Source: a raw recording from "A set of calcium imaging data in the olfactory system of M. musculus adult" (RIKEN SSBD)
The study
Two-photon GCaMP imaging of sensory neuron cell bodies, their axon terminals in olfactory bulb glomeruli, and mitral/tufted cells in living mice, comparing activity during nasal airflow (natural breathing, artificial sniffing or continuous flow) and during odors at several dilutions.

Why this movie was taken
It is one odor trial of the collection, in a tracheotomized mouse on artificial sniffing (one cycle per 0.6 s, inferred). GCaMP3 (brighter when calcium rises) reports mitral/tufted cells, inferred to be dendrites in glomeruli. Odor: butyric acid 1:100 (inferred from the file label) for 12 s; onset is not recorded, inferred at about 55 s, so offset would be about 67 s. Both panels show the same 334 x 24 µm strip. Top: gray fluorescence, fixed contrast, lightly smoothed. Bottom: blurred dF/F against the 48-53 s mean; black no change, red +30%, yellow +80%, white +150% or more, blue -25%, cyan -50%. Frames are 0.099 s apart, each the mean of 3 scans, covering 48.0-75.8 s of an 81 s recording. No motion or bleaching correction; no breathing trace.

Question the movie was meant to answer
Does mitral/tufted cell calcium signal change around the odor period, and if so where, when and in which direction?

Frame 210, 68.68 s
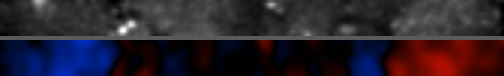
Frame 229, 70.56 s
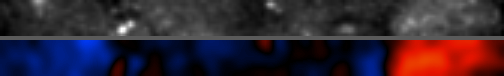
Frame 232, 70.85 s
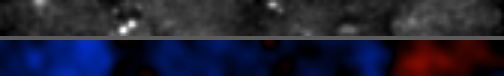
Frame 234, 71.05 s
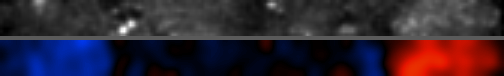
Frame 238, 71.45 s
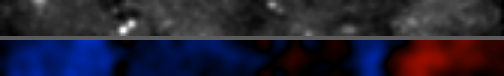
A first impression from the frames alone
Sniff-locked bursts build up over about 6 s after the odor instead of fading. Seen: peaks in the most active part go from about 15-18% near 68-69 s to 30-37% near 70-70.6 s, 45% at 72.3 s and 62% at 74.1 s, then ease to 53% by 75.3 s. Troughs also rise to the low 20s. Pre-odor beats were mostly under 10-14%, and 62% approaches the late odor peaks of about 67-70%. Simple washout should shrink the beats. Inference: slow recovery from adaptation, or release from presynaptic or local inhibition, overshoots the earlier gain. Alternatively, residual odor at falling concentration drives a highly sensitive glomerulus as it recovers from adaptation. The slow rise and late peak need a process lasting seconds, much longer than a calcium indicator decay.

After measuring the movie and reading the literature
Sniff bursts grow again after odor ends
In one spot of a mouse's smell centre, in four of four trials, activity tied to each artificial sniff drops to near its pre-odor size when a strong odor ends and then grows over about four to seven seconds to three or four times that size, while two other odor-responding spots in the same strip stay almost silent; the cause is untested.

Untested first: nothing here measures odor at the nose, sensory input, other dilutions or long clean air, so the cause is inferred. All trials come from one field.

The observation holds in 4 of 4 trials. When odor ends near 67 s, sniff-locked bursts in the far-end glomerulus drop to near pre-odor size, then grow: peaks go from 15% to 56% at 74.1 s in the main movie (63% at the hot spot). Fitted beats reach 3.2-4.1 times their pre-odor amplitude. In movie 20 odor comes 0.9 s later and so does the rebound, tying it to offset rather than recording time. Easing before the excerpt ends is clear in two movies, slight in one, absent in movie 20.

It is local. Glomerulus G1 nearly loses its air beat (4 of 4) and G2 does not grow, although both were strongly excited. The middle region is less clean: its weak air beat dips and climbs back to about pre-odor size in two movies, not in the other two. It does not clearly exceed pre-odor, so stronger sniffing is unlikely, but a slow recovery of air responses is partly supported.

Timing helps. Relative to the middle region, post-odor bursts come 0.13-0.14 cycle (0.08 s) later than odor bursts in 4 of 4. They precede pre-odor air beats clearly in 3 of 4. This suits a weak odor, but also an enlarged air response.

Processing could not create it: drift is sub-pixel, the gray panel agrees, bleaching acts the other way, and averaging three scans only blurs beats. Axial movement is not measured directly, but the change is confined to one glomerulus.

Best explanation (about 50%, inferred): falling traces of butyric acid drive a very sensitive, heavily adapted pathway as it recovers. This glomerulus responds most strongly and a frame before G1 in 3 of 4. High-affinity glomeruli are often non-monotonic in concentration, and sensory neurons recover substantially within 6 s, though glomerular recovery after 30 s odor took minutes. The main rival (28%) is an odor-free rebound of the airflow response. The first reader listed both; the movie cannot separate them. The point that the rise outlasts indicator decay is sound. The claim that washout must shrink the beats fails for a saturated glomerulus.

Nearest known is PMC13066794, where post-odor patterns are inverse to the odor pattern. New here is regrowth in a strongly excited glomerulus; I found no print account, and the source paper was not available. Decisive tests: an odor sensor, a dilution series, and sensory-terminal imaging.

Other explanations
1. Odor-free rebound of the airflow (mechanosensory or spontaneous) beat through slow release from inhibition or intrinsic overshoot: about 28%. For: bulb OFF responses are known; the phase moves toward the air phase (4 of 4); the middle region's air beat partly recovers in parallel (2 of 4). Against: G1 and G2 fall silent within about 1 s, so inhibition driven by them should lift quickly, not over 4-7 s; G3 grows to 3.2-4.1 times its pre-odor beat; the phase stays short of pre-odor in 3 of 4.
2. Odor returns from dead volume, desorption or mucus: about 14%. For: earlier rise in later movies (early post-odor means 10, 9, 16, 24%; intervals unknown). Against: G1, late in odor as strong as G3, shows nothing, 4 of 4. A trace return merges with the leading explanation.
3. Stronger sniffing or global state change: about 3%. Against: G1, G2 and middle beats do not clearly exceed pre-odor; period unchanged.
4. Plain recovery to the normal air response: about 3%. Against: G3 exceeds it at least threefold, 4 of 4.
5. Motion, focus, bleaching or display: about 2%. Against: sub-pixel drift, gray panel agrees, bleaching would lower signal. Averaging 3 scans (0.099 s) only blurs 0.6 s beats and cannot make a seconds-long rise; dF/F uses one fixed baseline. The strip is one optical plane, so z-movement is not directly measured. The excerpt stops at 75.8 of 81 s, hiding the end.

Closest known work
Nearest opened: PMC13066794. Same: mouse mitral/tufted glomerular dendrites active for many seconds after odor. Differs: OFF patterns are anticorrelated with ON (5 s odors); here a strongly excited glomerulus reactivates in nearly its odor pattern, sniff by sniff, after a drop. It cites Patterson et al. 2013 on odor afterimages (not opened). What is left as new: the seconds-long regrowth of sniff-locked beats in one previously excited glomerulus.
PMC3578271 (opened): OFF responses at offset in 2% of glomerular regions and 3% of juxtaglomerular cells; transient rise at offset, no regrowth in the passages read.
PMC11908152 (opened): high-affinity mitral/tufted glomeruli are often non-monotonic in concentration; offset dynamics not in the passages read.
PMC8059884 (opened): slow return to baseline or facilitating glutamate input; butyric acid at 0.08 ppm; no regrowth in the passages read.
PMC6397952 (opened): some mitral/tufted cells prefer concentration decrements, on a single-sniff scale.
PMC8474650 (opened): sensory neurons recover substantially by 6 s; mitral/tufted recovery left open.
PMC4585128 (opened): adaptation after 30 s odor recovers over minutes, which does not favour full recovery within 7 s.
PMC5890244 (opened): nothing relevant in the passages read.
PMC9352350 (opened): acid glomeruli respond at 100-1000 times lower concentration than to related aldehydes or esters.

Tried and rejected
Motion (landmark registration), repeated frames and saturation, colour-scale artefact (gray panel), global sniff or state change, recovery to an ordinary air response. Narrowed after re-checking: beats do not vanish at offset but fall near pre-odor size; post phase is earlier than air in 3 of 4, not 4 of 4; the middle region is not a flat control in movies 16 and 17. G1 phase after odor was not used (amplitude under 1%). Middle-G3 and G2-G3 correlations after odor (0.54-0.75 and 0.35-0.72) reflect a shared sniff rhythm and perhaps slight scattered light; they do not show growth in G2. One search was refused, quota spent.

